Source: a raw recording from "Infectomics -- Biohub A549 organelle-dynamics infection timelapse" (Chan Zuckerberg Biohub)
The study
Live A549 human lung adenocarcinoma cells carrying fluorescent reporters are imaged in 3D over time on Mantis, a combined label-free and light-sheet microscope, under three conditions: uninfected, dengue virus (MOI 5) and Zika virus (MOI 5), with 81 fields each.

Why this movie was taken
It is one field of the uninfected control well B2 (no virus or vehicle added), one of many recorded for comparison with the infected wells; it was not chosen for what it shows. Left panel: fluorescence, green = CAAX-mScarlet (plasma membrane), magenta = H2B-IFP (nucleus). Right panel: label-free phase of the same field, one plane. There are 11 frames, 120 min apart, from 5 h to 25 h after the other wells were infected (taking the archive's 'hours post perturbation' as the first frame); 0.260 µm per pixel. The fluorescence is a projection that may not span the cells' whole depth, shown at fixed contrast with gamma 0.7; the brightest parts can saturate. No correction for bleaching, drift or focus was added. Fields of one well can overlap, so they are not independent replicates.

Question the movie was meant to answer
How do the plasma membrane, nuclei and label-free appearance of uninfected cells behave over these 20 h, as a reference for the infected wells?

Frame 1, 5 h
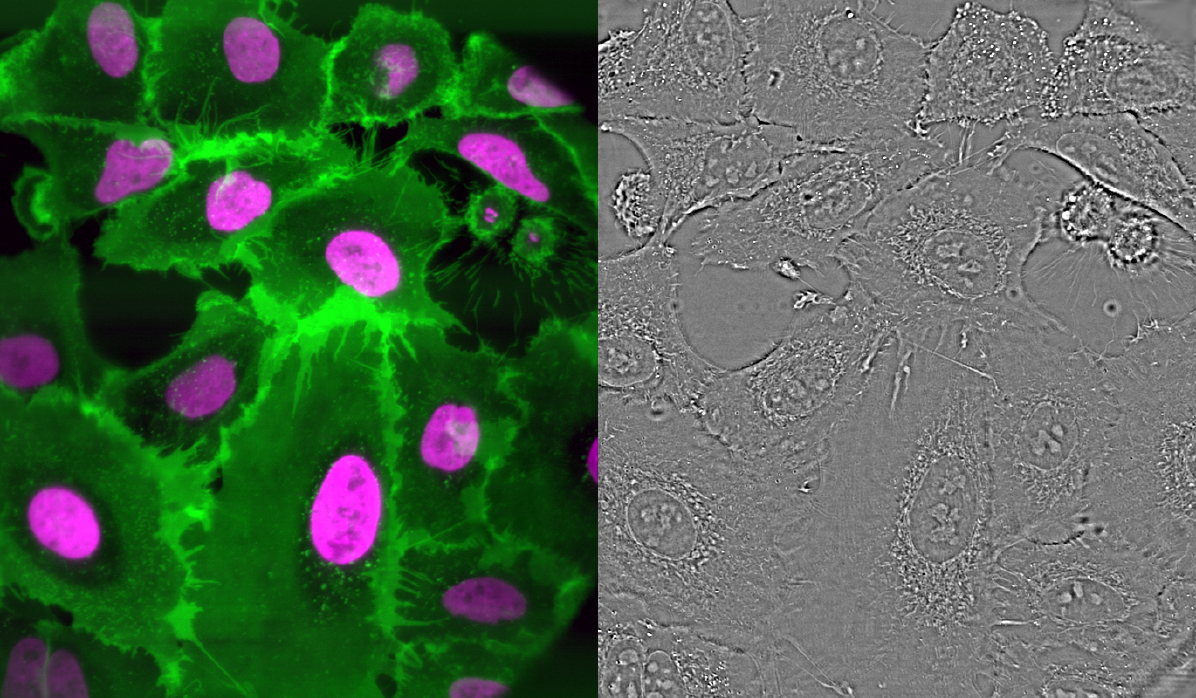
These are A549 cells, an epithelial line from a human lung adenocarcinoma, growing as a flat, nearly confluent sheet. Each cell carries CAAX-mScarlet, held in the inner leaflet of the plasma membrane by a lipid tail, and H2B-IFP, a histone built into chromatin. The markers therefore report cell edges and protrusions, and nuclear shape and division, while phase shows nucleoli and the granular organelles around nuclei. With no virus added, this well sets the baseline of migration, division and spontaneous death against which dengue or Zika effects can be judged.

At 5 h most cells look healthy: they are well spread, with smooth interphase nuclei whose H2B-poor patches match the nucleoli in phase. CAAX is strongest where neighbours meet in spiky, fringed borders, probably because membranes overlap or ruffle there. Cell-free gaps remain, leaving room to spread. CAAX puncta inside cells are probably endosomal or other vesicle membranes.

Beside the right-hand gap, two small round cells hold compact H2B and sit among thin fibres radiating over the substrate. They are probably daughters finishing division, still tethered by retraction fibres, although dying cells could also round up; respreading would decide it. H2B brightness differs between cells, probably through unequal reporter expression and DNA content.

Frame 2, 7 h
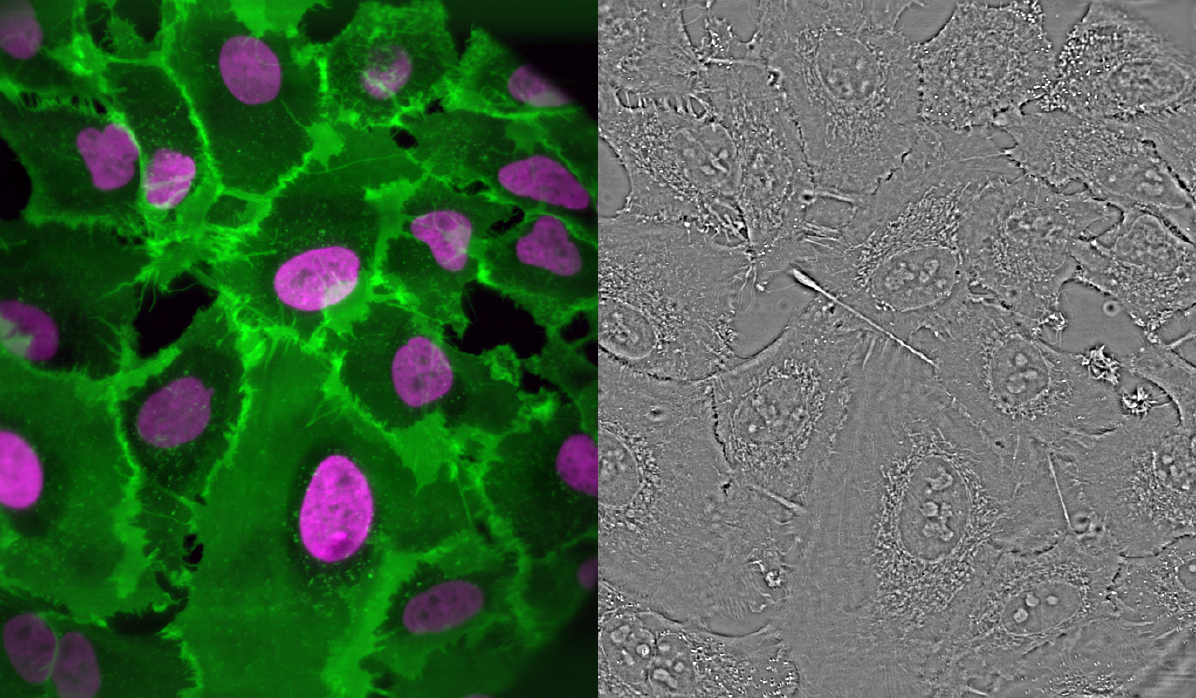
The two rounded cells beside the right-hand gap have very probably completed division and respread. Two flat cells with similar, irregular H2B nuclei now flank that site, and the compact chromatin and radiating retraction fibres are gone. This favours daughters over dying cells, although two hours is too long to trace them directly. Their chromatin has decondensed, and the indented nuclei fit early G1, before flattening smooths the nuclear envelope. Phase-bright clumps near the gap lack H2B and are probably debris.

The rest of the sheet is migrating and filling open space. Both large gaps have shrunk as neighbours advance, and the central cell has shifted and turned its nucleus. The broad CAAX-rich zone below it has become narrower, spiky contacts, probably because overlapping lamellae slid apart or retracted while junctions were remodelled. Where CAAX sheets cross nuclei, membrane folds or overlapping neighbours are likely.

No other cell is visibly in mitosis, and nucleoli remain distinct.

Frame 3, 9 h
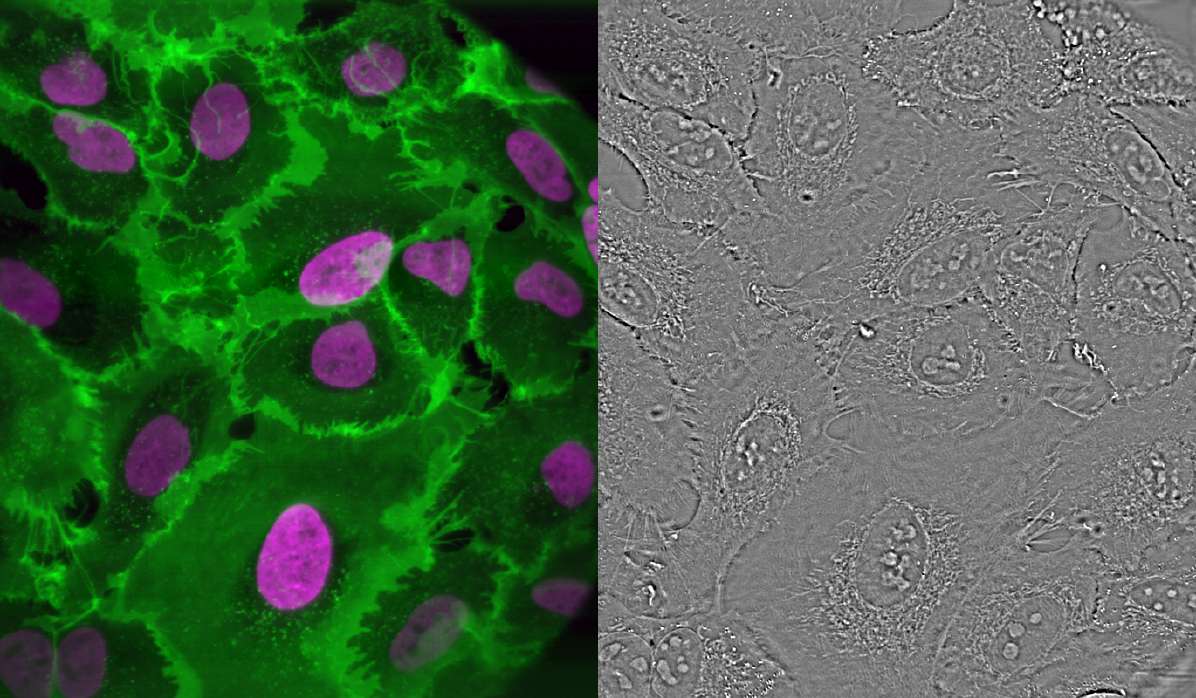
The sheet is closing its gaps by spreading and by cells rearranging. The large gap left of the central cell is now covered by CAAX-labelled membrane, and the right-hand gap is reduced to small openings. The cell that lay beside the right-hand gap has moved leftward beneath the central cell and has a new curved, fringed border with the large cell below. The large cell's nucleus has shifted down and left while the central nucleus went slightly right, so this is independent migration rather than stage drift. Probably actin-driven lamellae advance and adhesions are remade, with spiky edges where membranes overlap. Small new openings between other cells suggest that local pulling can outpace spreading.

The two presumed daughters remain flat and interphase. One nucleus is now a smoother oval while its partner stays angular, perhaps squeezed by crowding, so post-mitotic rounding out is only partial.

No cell is visibly dividing or dying; nucleoli and perinuclear granules persist. Nuclear identities at upper left are uncertain across two hours.

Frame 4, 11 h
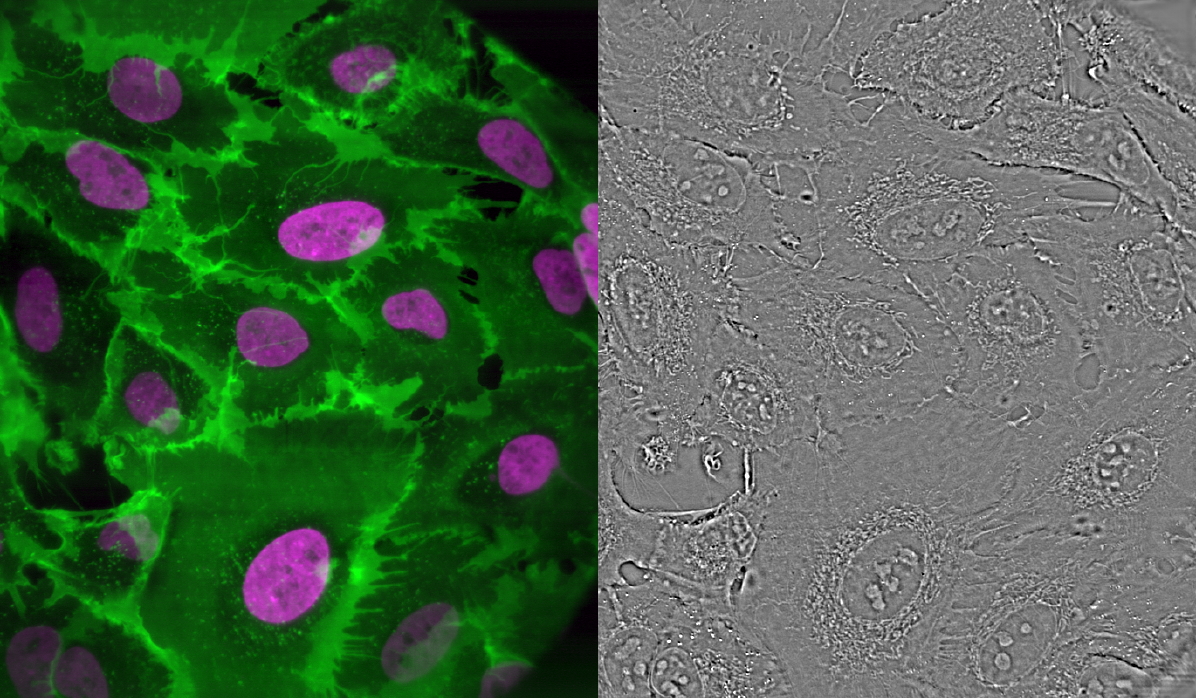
The most likely event is a division at lower left, completed between frames. The cell with a large oval nucleus at 9 h has very probably been replaced by two small, angular cells with dim, smaller H2B nuclei, one above and one below a newly opened gap. Together the two nuclei hold about as much H2B signal as the single one did, split roughly 60:40, as expected if one set of chromatin was shared out. Mitotic rounding would pull the mother's margins off the substrate and leave such a gap. Fine CAAX threads across it are probably retraction fibres. No mitotic figure was caught, so a shrunken mother beside an immigrant is not excluded. The CAAX-rich clumps in the gap are granular in phase and lack H2B, so they are probably debris or shed membrane.

At right, the nucleus near the field edge trails a thin H2B thread out of view and has a small H2B speck on its other side. These are probably a chromatin bridge to an unseen sister and a micronucleus, left by an earlier faulty segregation.

Elsewhere, cells exchange positions while contacts largely hold. The central nucleus has turned and moved up, the cell below it has slid left, and one earlier presumed daughter has moved down from its partner. The left-edge gap has closed, but small openings persist on the right. No nucleus looks clearly apoptotic.

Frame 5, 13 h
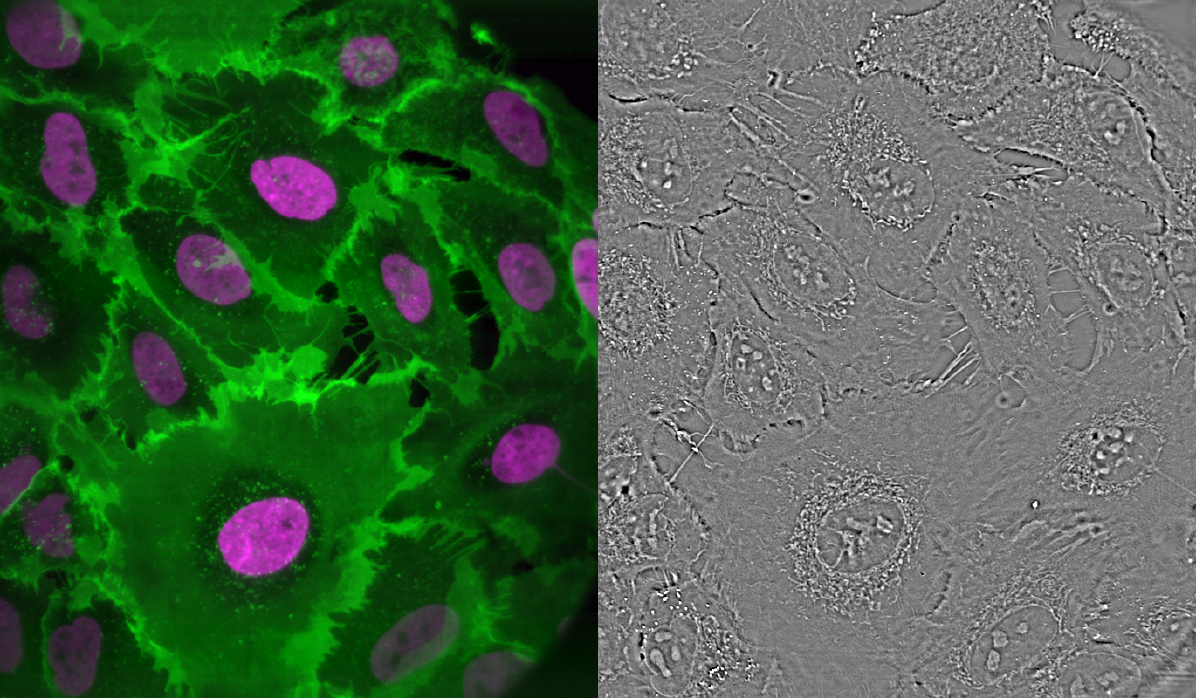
The sheet has closed its lower-left gap but torn open elsewhere. The large lower cell has spread leftward over most of the bare area, leaving small holes crossed by CAAX threads. The upper presumed daughter's nucleus is now a smoother, longer oval, which fits respreading in early G1. Its partner cannot be followed with certainty, because two dim nuclei now lie to the left.

The central cell and its lower neighbour moved up and left together, further than most cells on the right, which barely moved. Openings widened on both sides of the narrowing cell between these groups, and the CAAX fibres spanning them are probably retraction fibres or persisting contacts under actomyosin tension.

At the top, one nucleus is rounder and its H2B mottled, and its nucleoli are no longer distinct in phase. This may be early prophase, but overlying CAAX puncta and granules or focus could mimic it. In the left-edge nucleus, H2B fades gradually on one side beneath puncta and granules, so it may be indented there or may simply lie partly outside the projection. Neither looks clearly apoptotic. The right-hand nucleus still carries its H2B thread and speck, as expected of a long-lived chromatin bridge.

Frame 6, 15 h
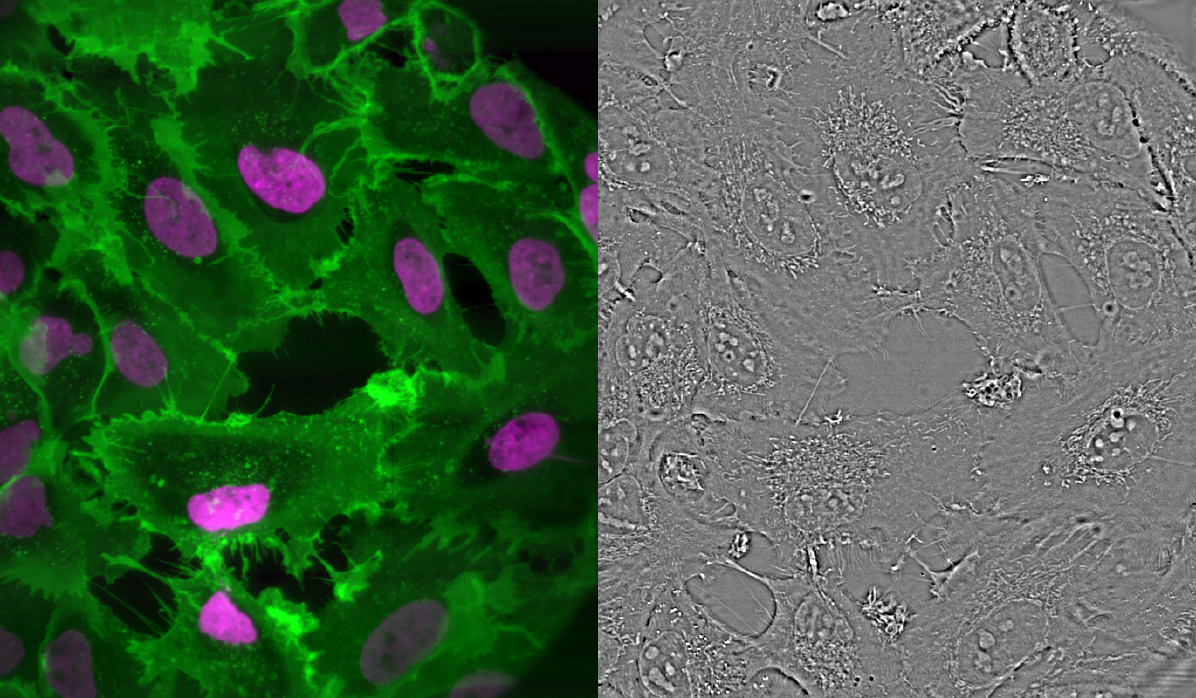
The large bright-H2B cell has very probably divided between frames. Two smaller, angular nuclei, both with its strong H2B signal, now lie one above the other where its single oval nucleus was. A thin H2B thread about 12 µm long joins them through the CAAX-rich neck between the cells. It is probably a chromatin bridge left by incomplete segregation, although histone H2B can also sit in a cytokinetic bridge without DNA (PMC6912571). Mitotic rounding probably explains the torn sheet: as the mother drew in her wide margins, a large gap opened above and smaller ones below, crossed by threads that are probably retraction fibres. The upper daughter has already respread broadly and shows nucleoli, so mitosis was over well before this frame. CAAX-bright, granular clumps at the gap edges lack H2B and are probably debris or shed membrane.

At the top, the mottled nucleus has given way to a compact nucleus and a small, strongly outlined cell with only scraps of H2B. This fits prophase at 13 h followed by division, with much of the rounded cell's chromatin outside the projection, but a fragmenting nucleus is not excluded.

At the right, a phase-dark round body about 2 µm wide sits against the nucleus with the H2B thread. At the left, one nucleus carries a bud, perhaps a nuclear bleb; death is not evident.

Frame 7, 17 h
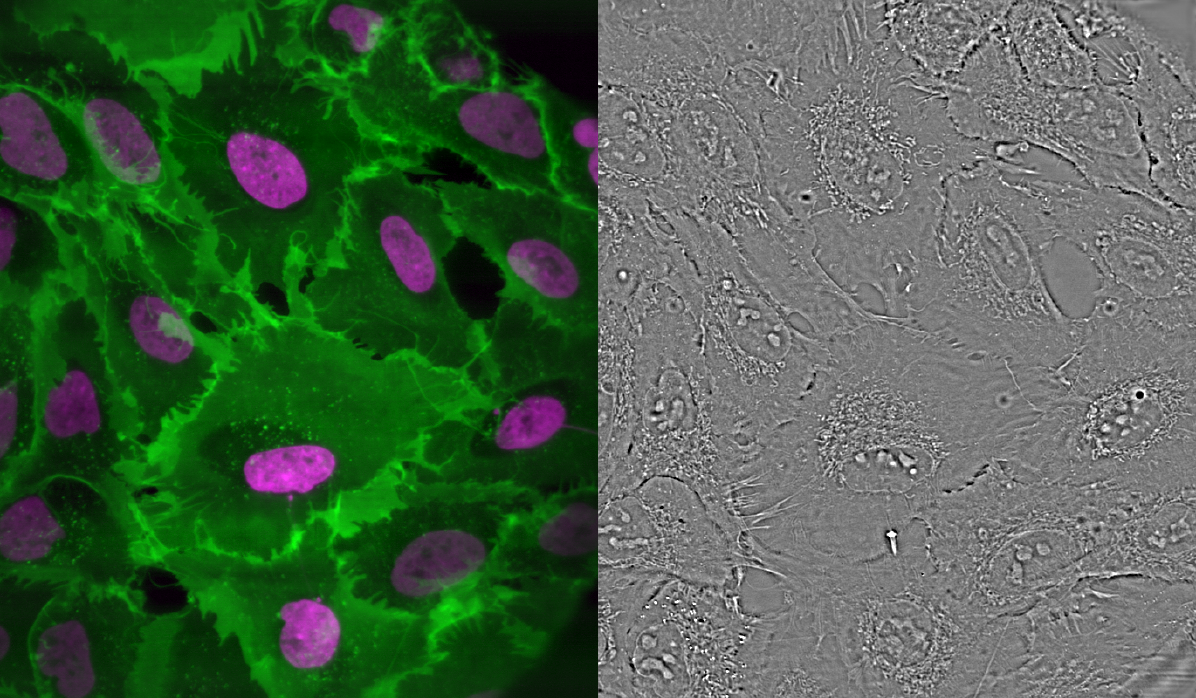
The two presumed daughters of the bright-H2B cell have separated and respread, supporting the division inferred at 15 h. The lower nucleus is larger and smoother and the upper one flatter, as expected from chromatin decondensation and spreading in G1, and a new CAAX border runs between the cells. The H2B thread joining the nuclei has not broken: it has stretched to about 23 µm and runs on across the border, with a speck where it leaves the upper nucleus. This favours a chromatin bridge over stretched nuclear tips. A compact phase-bright body with a CAAX patch lies on the border and on the thread, so it is probably the midbody or its remnant, and abscission may be unfinished. In other cells, chromatin caught in the bridge delays abscission (PMC8160109). A second thread still leaves the right-hand nucleus.

The upper daughter's broad lamella now covers most of the gap above it, and the lower gaps have largely closed. The CAAX-bright clumps have gone from the gap edges, either detached or engulfed.

At the top, the two nuclei are still unequal, but the dimmer cell has lost its strong outline and its H2B scraps have become one blurred nucleus. That favours a respreading daughter over a dying cell. Openings remain on the right, and no nucleus looks apoptotic.

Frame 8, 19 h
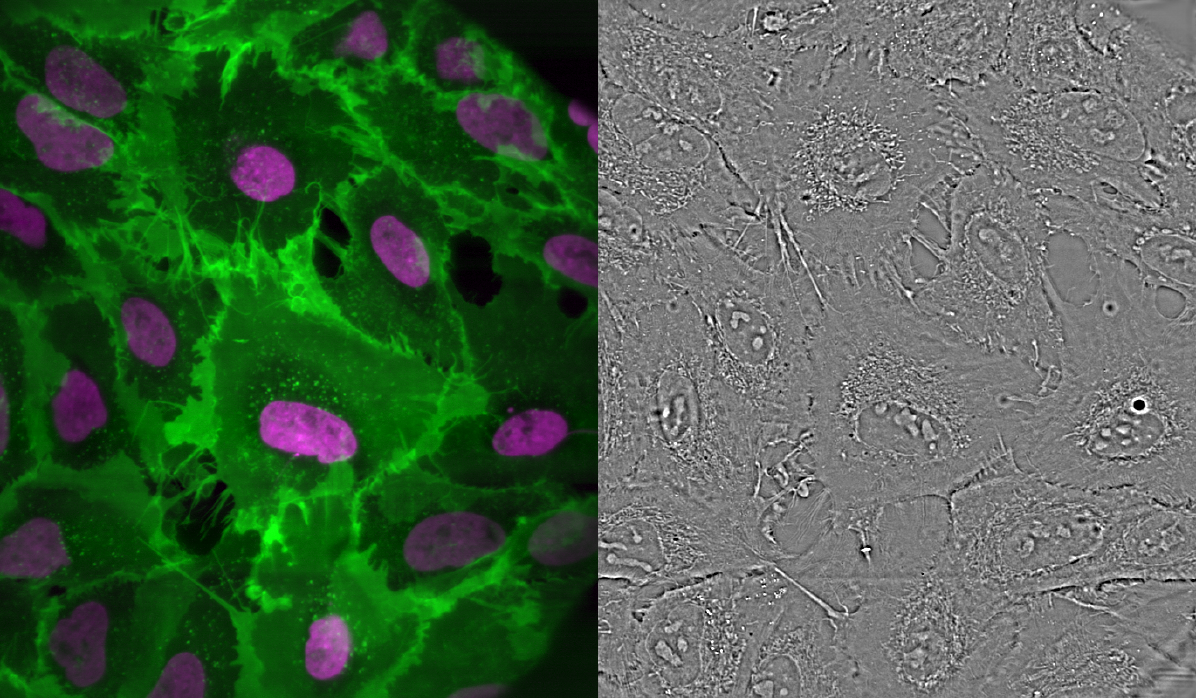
The two sisters of the 15 h division continue apart as interphase cells but are still linked by the H2B thread, now a faint bowed arc of roughly 40 µm from the upper nucleus towards the lower one. The compact phase-bright body still lies along it, supporting a midbody or its remnant. A chromatin bridge can therefore outlast mitosis by at least four hours here. The upper nucleus has moved up and enlarged, consistent with G1 spreading, with distinct nucleoli. The lower one looks narrower, but it also lost about a third of its H2B signal, so part of it probably lies outside the projection.

At the top, the two nuclei once unequal are now the same size, about 120 µm² each, with similar H2B. The division suspected since 13 h has very probably been completed.

The upper sister's lower-left margin has pulled back, opening a gap strung with parallel retraction fibres. Its opposite side meets the top-central cell in thick, spiky CAAX overlaps. That cell's nucleus looks smaller and rounder mainly because its H2B fades on one side, with about 40% of the signal gone; it has probably tilted partly out of the projection, and its chromatin is not condensed.

At the right, the round phase-dark body has grown to about 3 µm. Older holes have closed while new ones opened nearby, so tension and spreading still trade off. No nucleus looks apoptotic.

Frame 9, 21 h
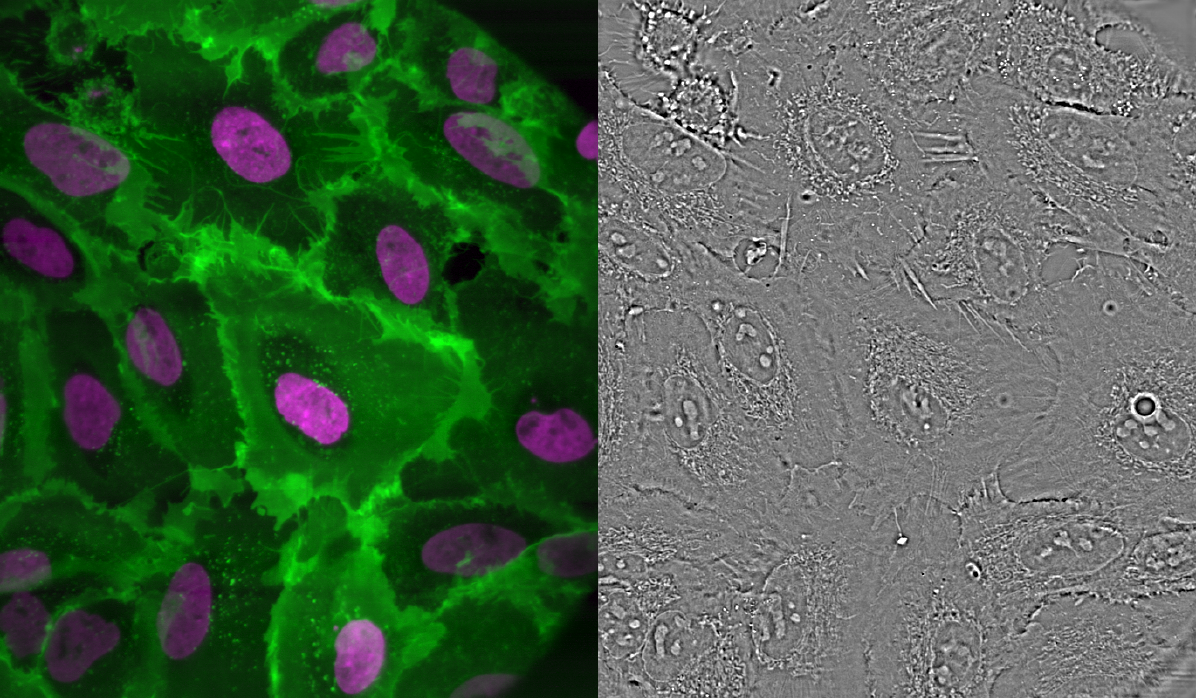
At upper left, one cell has rounded up and pulled off the substrate. One of the two nuclei there is gone, and two similar-sized, granular round bodies now sit in a new gap amid radiating CAAX fibres. The pairing and retraction fibres fit daughters late in division, but each body shows only small, weak H2B patches and looks blebby. Apoptosis is therefore a serious alternative, unless most of their chromatin lies above the projected depth. Respreading would decide it.

The top-central nucleus has regained its full outline and most of its H2B signal, with clear nucleoli, so its apparent shrinkage at 19 h was not mitotic condensation.

The upper sister keeps a broad footprint while its nucleus has turned and shortened, probably as tension on it changed. The H2B thread from it is fainter and can be followed clearly only to the phase-bright body between the sisters, about 24 µm away. A compact speck now sits at the lower sister's nuclear edge. The bridge is probably thinning or has parted on the lower side, perhaps leaving a micronucleus there. The upper sister's fibre-strung gap has closed, and most right-hand holes have shrunk or sealed.

At the right, the nucleus is newly notched beneath the round phase body, which has swollen to about 5 µm. Steady growth beside the nucleus, and a phase contrast opposite to that of nucleoli until now, favour a fluid-filled vacuole over adherent debris.

